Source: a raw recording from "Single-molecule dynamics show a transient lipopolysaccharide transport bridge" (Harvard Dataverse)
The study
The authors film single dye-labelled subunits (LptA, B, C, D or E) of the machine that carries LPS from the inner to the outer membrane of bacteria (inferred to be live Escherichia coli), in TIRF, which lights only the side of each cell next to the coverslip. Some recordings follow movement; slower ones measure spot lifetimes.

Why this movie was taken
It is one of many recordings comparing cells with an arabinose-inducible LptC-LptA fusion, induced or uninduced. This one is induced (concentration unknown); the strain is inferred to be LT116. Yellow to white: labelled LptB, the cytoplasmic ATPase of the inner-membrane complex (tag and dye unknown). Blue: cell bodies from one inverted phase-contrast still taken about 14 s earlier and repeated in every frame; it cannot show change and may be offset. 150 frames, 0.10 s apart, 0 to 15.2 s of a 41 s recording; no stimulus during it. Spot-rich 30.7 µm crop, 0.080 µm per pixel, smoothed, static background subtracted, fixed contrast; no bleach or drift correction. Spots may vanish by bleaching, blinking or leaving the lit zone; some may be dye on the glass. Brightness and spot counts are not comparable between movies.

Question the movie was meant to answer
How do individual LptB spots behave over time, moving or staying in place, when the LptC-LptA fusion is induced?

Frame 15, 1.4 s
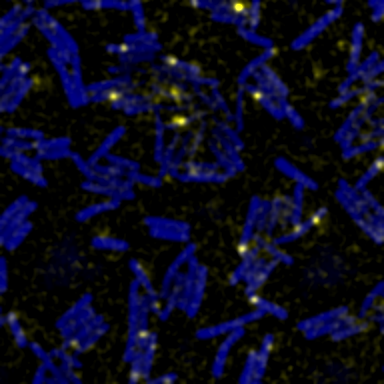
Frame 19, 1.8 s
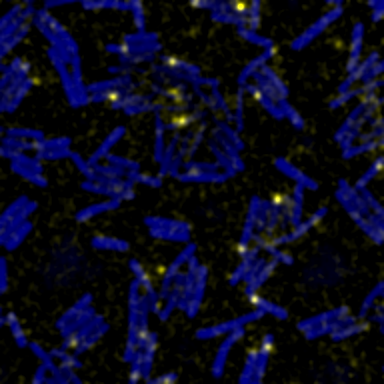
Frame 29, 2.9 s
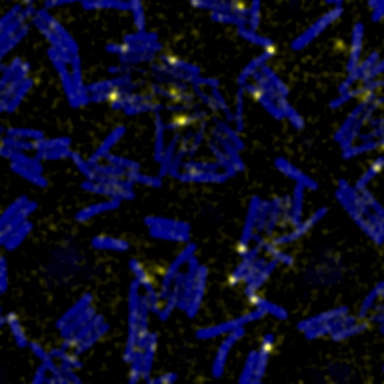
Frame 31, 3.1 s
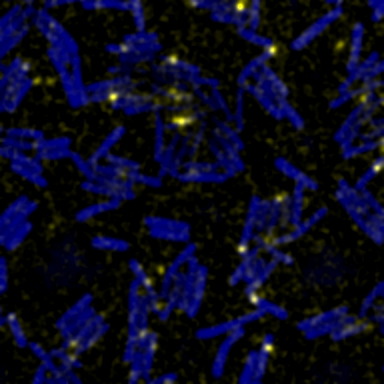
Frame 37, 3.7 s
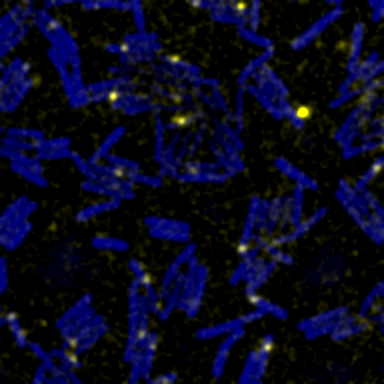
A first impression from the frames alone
Long-lasting spot beside the thin cell later stretches and shifts along that cell. The notes do not cover this site. A faint spot is seen there at 1.2 s. From 8.2 s a compact spot at nearly the same place is visible in most sampled frames to 11.9 s, when it looks stretched sideways. From 13.4 s the signal lies roughly 0.4 µm further along the thin cell (read by eye from the close-ups), and at 14.7 and 15.2 s it is a streak roughly parallel to that cell. A single bridged complex should stay a round, fixed spot. Inference: an LptB complex may have lost its tether and begun confined movement along one cell's inner membrane, which would be one of the few fixed-to-mobile candidates here. A second molecule switching on close by, or dye in the gap between cells, also fits. The signal sits slightly off the outline, which the early phase still could explain.

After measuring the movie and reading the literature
Apparent spot movement is probably neighbouring blinking dyes
At one site, a glowing spot that seemed to slide and stretch beside a bacterium is better explained by two or three fixed light sources less than a micrometre apart, switching on at different times, than by one moving LptB complex.

LptB is the ATPase on the inner side of the LPS transport machine. A complex bridged to the outer membrane should stay put, so a fixed spot that starts to slide could be a bridge coming apart. The first reader saw such a change at one site beside a thin cell.

The decisive tests could not be run: the recording after 15.2 s and a simultaneous cell outline were not available.

What was seen is real. A round spot at (236, 96) is lit about frames 79-105, goes dark, returns in place at 113-118, then is dark for about 1.2 s. From frame 131 the light is centred about 0.4 µm along the cell, and in frames 137-150 it is elongated roughly parallel to it. Reference spots barely move, so this is not drift.

The proposed meaning is not supported. With A fixed from the middle frames and B from half of the late frames, two still points beat one freely moving point in 16 of 19 held-out late frames (15-16 for other spot widths). Fitted to late frames alone with three sources, the upper point lies within about 55 nm of the old spot: the old source relit while a new one appeared 0.57 µm away. Two points describe the late average better than an even streak.

One molecule jumping between two points would give the same fit, so brightness has to decide. The correlation is +0.27, not different from zero. Jumping with dwells of 50 ms or more reaches it in at most 0.7% of simulations, independent sources in 14%.

Some measurements go the other way. Total late brightness (145) is close to the earlier single spot (136), as one shared molecule would give. In the middle frames a free point leaves slightly less residual than three fixed ones, though immobile reference spots show a comparable excess over one fixed point. Very fast hopping or very slow creep remains open.

This explanation must not be extended to other shifting spots. Among 16 testable sites in five movies, two fixed points beat one moving point at 7, decisively at 2, and lost at 9, six of them clearly. Shifts occur with and without induction, so nothing here is tied to the fusion.

All three sources lie 0.16-0.56 µm outside the earlier phase outline; dye on glass is possible but unproven. Smoothing and exposure time blend neighbours into a streak, and sparse stills hid the dark gap.

The source paper could not be opened. Switching dyes that mimic clusters in bacteria, and stuck dye in TIRF, are in print. I read this as ordinary false movement.

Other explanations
1. One LptB complex released and diffusing along the cell, about 7%. For: stretch along the cell axis, conserved total brightness. Against: fixed model wins 16 of 19 held-out frames; A returns to place; 1.2 s dark gap; in simulated confined diffusion the two-fixed/moving ratio is 2.46 (1.9-2.99), data 0.72. The correlation alone does not exclude slow motion (D 0.02-0.05 µm2/s reaches the data in 10-18% of runs); the fit-ratio simulation used only one, faster step size.
2. One molecule hopping between two docking points, about 10%. For: conserved total; simulated hopping gives a fit ratio of 0.70, like the data, so the fit cannot reject it. Against: missing anticorrelation (<=0.7% for dwells of 50 ms or more, 2.7% for 20 ms). This assumes the chosen brightness noise; faster hopping is not excluded.
3. Drift, focus or motion of this cell, about 3%. Against: stable references, A reappears in place. Motion of this single cell is not testable with one earlier still.
Location is a separate, undecided question. A, B and C lie 0.16, 0.32 and 0.56 µm outside the thresholded phase outline. The best phase offset, (+1, -2) px over the field, does not bring them onto the cell. Of 1,157 detections, 26% lie >0.25 µm outside the mask. Dye on glass, or membrane LptB in a cell that moved or tilted after the still, are both possible.

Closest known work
Nearest opened: PMC6372142 (passages): Halo-tag dyes in live E. coli; repeated photoswitching of single molecules produces apparent clusters, and residual background localisations occur outside cells. Same: switching dye labels in bacteria and off-cell background. Different: not Lpt, and not neighbours mistaken for motion. Left as new: nothing of biological interest, only this instance.
PMC3774629 (passages): dye stuck to the substrate gives immobile spots that skew TIRF mobility data. Same: immobile substrate dye in TIRF. Different: receptor labelling (EGFR) on other cells, no switching pair.
PMC6760159 (abstract only): fitting overlapping emitters; a method, no such biology.
PMC11458178 (opened at matches): cites the source paper; the passages seen report no tracking.
PMC10794137 and PMC13742822: opened, no match for the search words.

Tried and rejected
Repeated frames: none. Drift: too small. Phase offset: 1-2 px over the field, up to about 4 px by quadrant; does not bring B or C onto the cell. One moving PSF, one fixed PSF and a uniform streak all fit the late frames worse. A free ellipse fits slightly better (759,541 against 806,347 for three fixed) but uses 7 values per frame against 4.
Withdrawn after checking: that this same effect repeats in 4 of 4 other movies. The simple shift detector cannot tell motion from blinking, and the two-fixed fit was decisive at only 2 of 16 testable sites.
Processing: the data are 2x enlarged, smoothed and clipped at zero, and this widens points and correlates neighbouring pixels, so residual sums are compared between models and with simulations on real background, not with a chi-square. Smoothing cannot create a second position 0.57 µm away, but it does blend A and B into a streak, as does averaging or 100 ms exposure. Only the first 15.2 of 41 s and one crop were available. Technical failures: a check, and a check for the grey movies (redone).

